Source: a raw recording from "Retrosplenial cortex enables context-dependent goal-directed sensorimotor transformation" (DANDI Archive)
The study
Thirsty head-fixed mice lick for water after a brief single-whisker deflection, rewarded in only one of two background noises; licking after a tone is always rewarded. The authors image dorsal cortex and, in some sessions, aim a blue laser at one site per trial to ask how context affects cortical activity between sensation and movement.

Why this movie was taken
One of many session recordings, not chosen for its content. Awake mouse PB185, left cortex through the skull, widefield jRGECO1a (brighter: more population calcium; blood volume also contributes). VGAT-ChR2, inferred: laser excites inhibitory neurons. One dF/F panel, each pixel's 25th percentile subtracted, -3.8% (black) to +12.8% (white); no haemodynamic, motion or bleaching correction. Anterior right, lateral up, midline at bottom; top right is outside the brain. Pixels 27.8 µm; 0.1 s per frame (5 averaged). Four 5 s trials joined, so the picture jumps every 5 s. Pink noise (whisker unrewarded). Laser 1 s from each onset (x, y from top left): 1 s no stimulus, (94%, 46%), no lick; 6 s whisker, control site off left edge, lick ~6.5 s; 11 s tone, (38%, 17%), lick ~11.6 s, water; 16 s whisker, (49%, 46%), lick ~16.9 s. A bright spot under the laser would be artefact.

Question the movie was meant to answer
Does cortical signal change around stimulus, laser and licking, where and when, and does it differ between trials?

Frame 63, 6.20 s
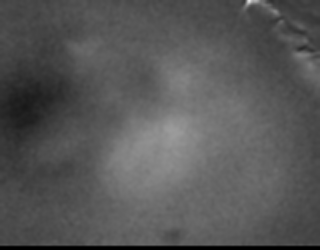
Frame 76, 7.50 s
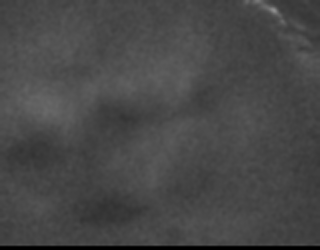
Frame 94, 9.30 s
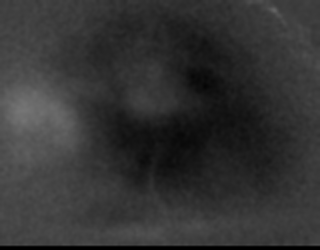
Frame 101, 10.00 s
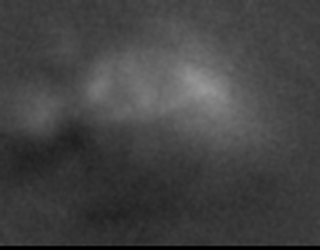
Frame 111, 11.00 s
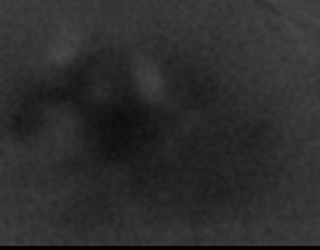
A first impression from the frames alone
Posterolateral cortex is silent while frontal and limb cortex activates in both whisker trials, but not in the spontaneous activation. Seen: at 6.2 and 6.8 s a deep low zone occupies posterior cortex while central and anterolateral cortex is high. At 16.4-17.0 s a low zone opens behind the laser target while frontal and medial cortex is high. The two zones partly overlap although the laser was at different sites. In the no-stimulus activation (2.2-3.4 s) posterior cortex rises with the rest. The skull edge is sharp in both whisker-trial cases, whereas the other deep pauses mostly occur when it is faint, so these two look unlike the quiet-state pauses. Inference: either the deflection and lick preparation actively suppress posterior cortex, or each laser inhibited it by a different route. The notes treat the two pauses separately and do not raise a shared cause.

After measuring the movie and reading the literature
"Off-brain" control laser quiets back of cortex
In two mice, the back of the cortex dimmed in all eight trials in which the supposedly harmless control laser was aimed just off the back edge of the picture, with or without a whisker touch or a lick, so the dark patch seen after one whisker touch goes with the laser.

What could not be tested comes first: there was no laser-off whisker-and-lick trial, and no control-site session in calcium mice lacking ChR2. The mechanism below is therefore inferred.

The first reader saw posterior cortex stay dark while frontal and limb cortex lit up in both whisker trials, and offered either whisker/lick suppression or two separate laser effects. The data favour the second. In trial 2 a posterior low of about 4 mm2 reaches -3% while limb and tongue/jaw cortex rise by about 6%. In trial 4 a shallower low (about -1%) flanks the laser spot and ends within a frame of laser-off. The zones barely overlap (Jaccard 0.02-0.04), and the trial-2 site is not low in trial 4.

The trial-2 zone follows the control beam, aimed just off the posterior image edge. In 8 of 8 control-laser trials, from four calcium movies and two mice, posterior signal was lower during the laser than in the rest of the trial (-2.3 to -5.0%), and no laser-free window of the same trial was lower. Five of the eight had no stimulus and seven had no lick. Other laser sites met the same criterion in 2 of 8 trials, both posterior targets (stratified exact p 0.0017). It was absent in 2 of 2 tdTomato control trials, and the single no-laser whisker trial gave +0.26. It is plain by eye in another mouse.

Measurements against the reading: spontaneous lows of equal depth exist, and 4.2% of no-laser pseudo-trials match the weakest control trial; trial 2 by itself is weak and partly recovers while the laser is on; two direct targets show little surrounding decrease; one control trial hardly rebounds; two traces begin falling before laser-on. These lower confidence in the mechanism more than in the 8-of-8 association.

The likely cause, untested, is stray light exciting ChR2 inhibitory neurons. Spread of blue photoinhibition by about 1 mm beyond the light is established (PMC6892606). A decrease through seen light is possible, though published retinal effects are increases. Percentile subtraction, joins and averaging cannot create a within-trial change; clipping only understates it.

The paper calls these trials non-stimulated and uses them as its reference; its no-ChR2 control covers wS1 and wM1/2. Fig 4C's control row might show the drop, but I could not view it. What is left as new is narrow: in these sessions an off-brain control spot was not neutral. Any effect on published results is untested.

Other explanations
A. Whisker/lick preparation suppresses posterior cortex. For: 2 of 2 whisker trials in this movie have a low zone. Against: 5 of 5 no-stimulus control-laser trials show the drop; zones do not overlap; whisker with laser at (61,46) gives +2.2; no-laser whisker trial +0.26 on-minus-rest, -0.8 onset-baselined, both inside baseline. ~0.05 as main cause; an added contribution with licking is untested.
B. Spontaneous fluctuation. For: laser-free lows of equal depth, 4.2% of pseudo-trials, 20% of onset-baselined pseudo-events below -1.5. Against: 8 of 8 timing. ~0.03 for the set; for trial 2 alone it cannot be dismissed (its map fits the others least, r 0.33-0.73).
C. The mouse sees the beam and visual cortex responds with a decrease. For: the place is about visual cortex; tdTomato cannot test this. Against: published retinal off-target responses are increases (PMC11543908); 0 of 3 frontal-laser trials show a comparable drop (-0.5, +0.7, +1.9). ~0.18.
D. Optical or blood artefact. Against: absent in 2 of 2 tdTomato control trials; the paper reports brightening, not dimming, of jRGECO1a by blue light. tdTomato does not exclude an unknown jRGECO1a dimming. ~0.06.
E. Motion. Against: skull-edge SD flat at ~0.5 through the drops in PB187. In this movie the edge does move in trial 2. ~0.02.

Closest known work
PMC6892606 (opened by keyword), the nearest: in VGAT-ChR2 mice blue-light photoinhibition spreads about 1 mm beyond the light, with FS neurons excited >1 mm away at high power. Same: proposed mechanism and scale. Left as new: a drop with a beam placed off the brain and used as the control.
PMC13313688 (opened): same data; off-brain light serves as the non-stimulated reference; the drop is not mentioned in the passages read.
PMC11543908 (opened by keyword): 473-637 nm light without opsin excites contralateral visual cortex through the retina. Same: unintended light effect on visual cortex. Differs: increase.
PMC4686123 (not opened, abstract only): retinal activation by optogenetic light and its behavioural artefact.
PMC7142160 (opened by keyword): suppression of posterior association areas in a whisker texture task. Differs: task-timed, no laser.
PMC8457825 (opened by keyword): heterogeneous off-target effects of inactivation in monkeys; light on the brain.

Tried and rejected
Whisker-evoked posterior suppression as the common cause (5 of 5 no-stimulus control-laser trials also show the drop). A shared zone (overlap 0.02-0.04). Onset-baselined single-trial statistics: too weak (main trial 2 -1.1, null 2.5th percentile -2.3), replaced by on-minus-rest with circular shifts and label permutation; that measure was chosen after seeing the traces. Radial profiles: clear ring decrease at (16,60), (16,31), (38,17), little or none at (49,46), (61,46).
Processing: subtracting each pixel's 25th percentile is constant over the clip and cannot make a within-trial change; joins fall at 0, 5, 10, 15 s, 1 s before each laser onset, and every comparison stays within a trial; 5-frame averaging blurs onset to 0.1 s; display floor clips up to 51% of posterior pixels (other2, 16 s), which only understates depth; uncorrected blood signal remains, but the tdTomato control shows no drop. Excerpts are four trials per session, so they may not represent the session. Searches found no published off-brain control-beam effect.

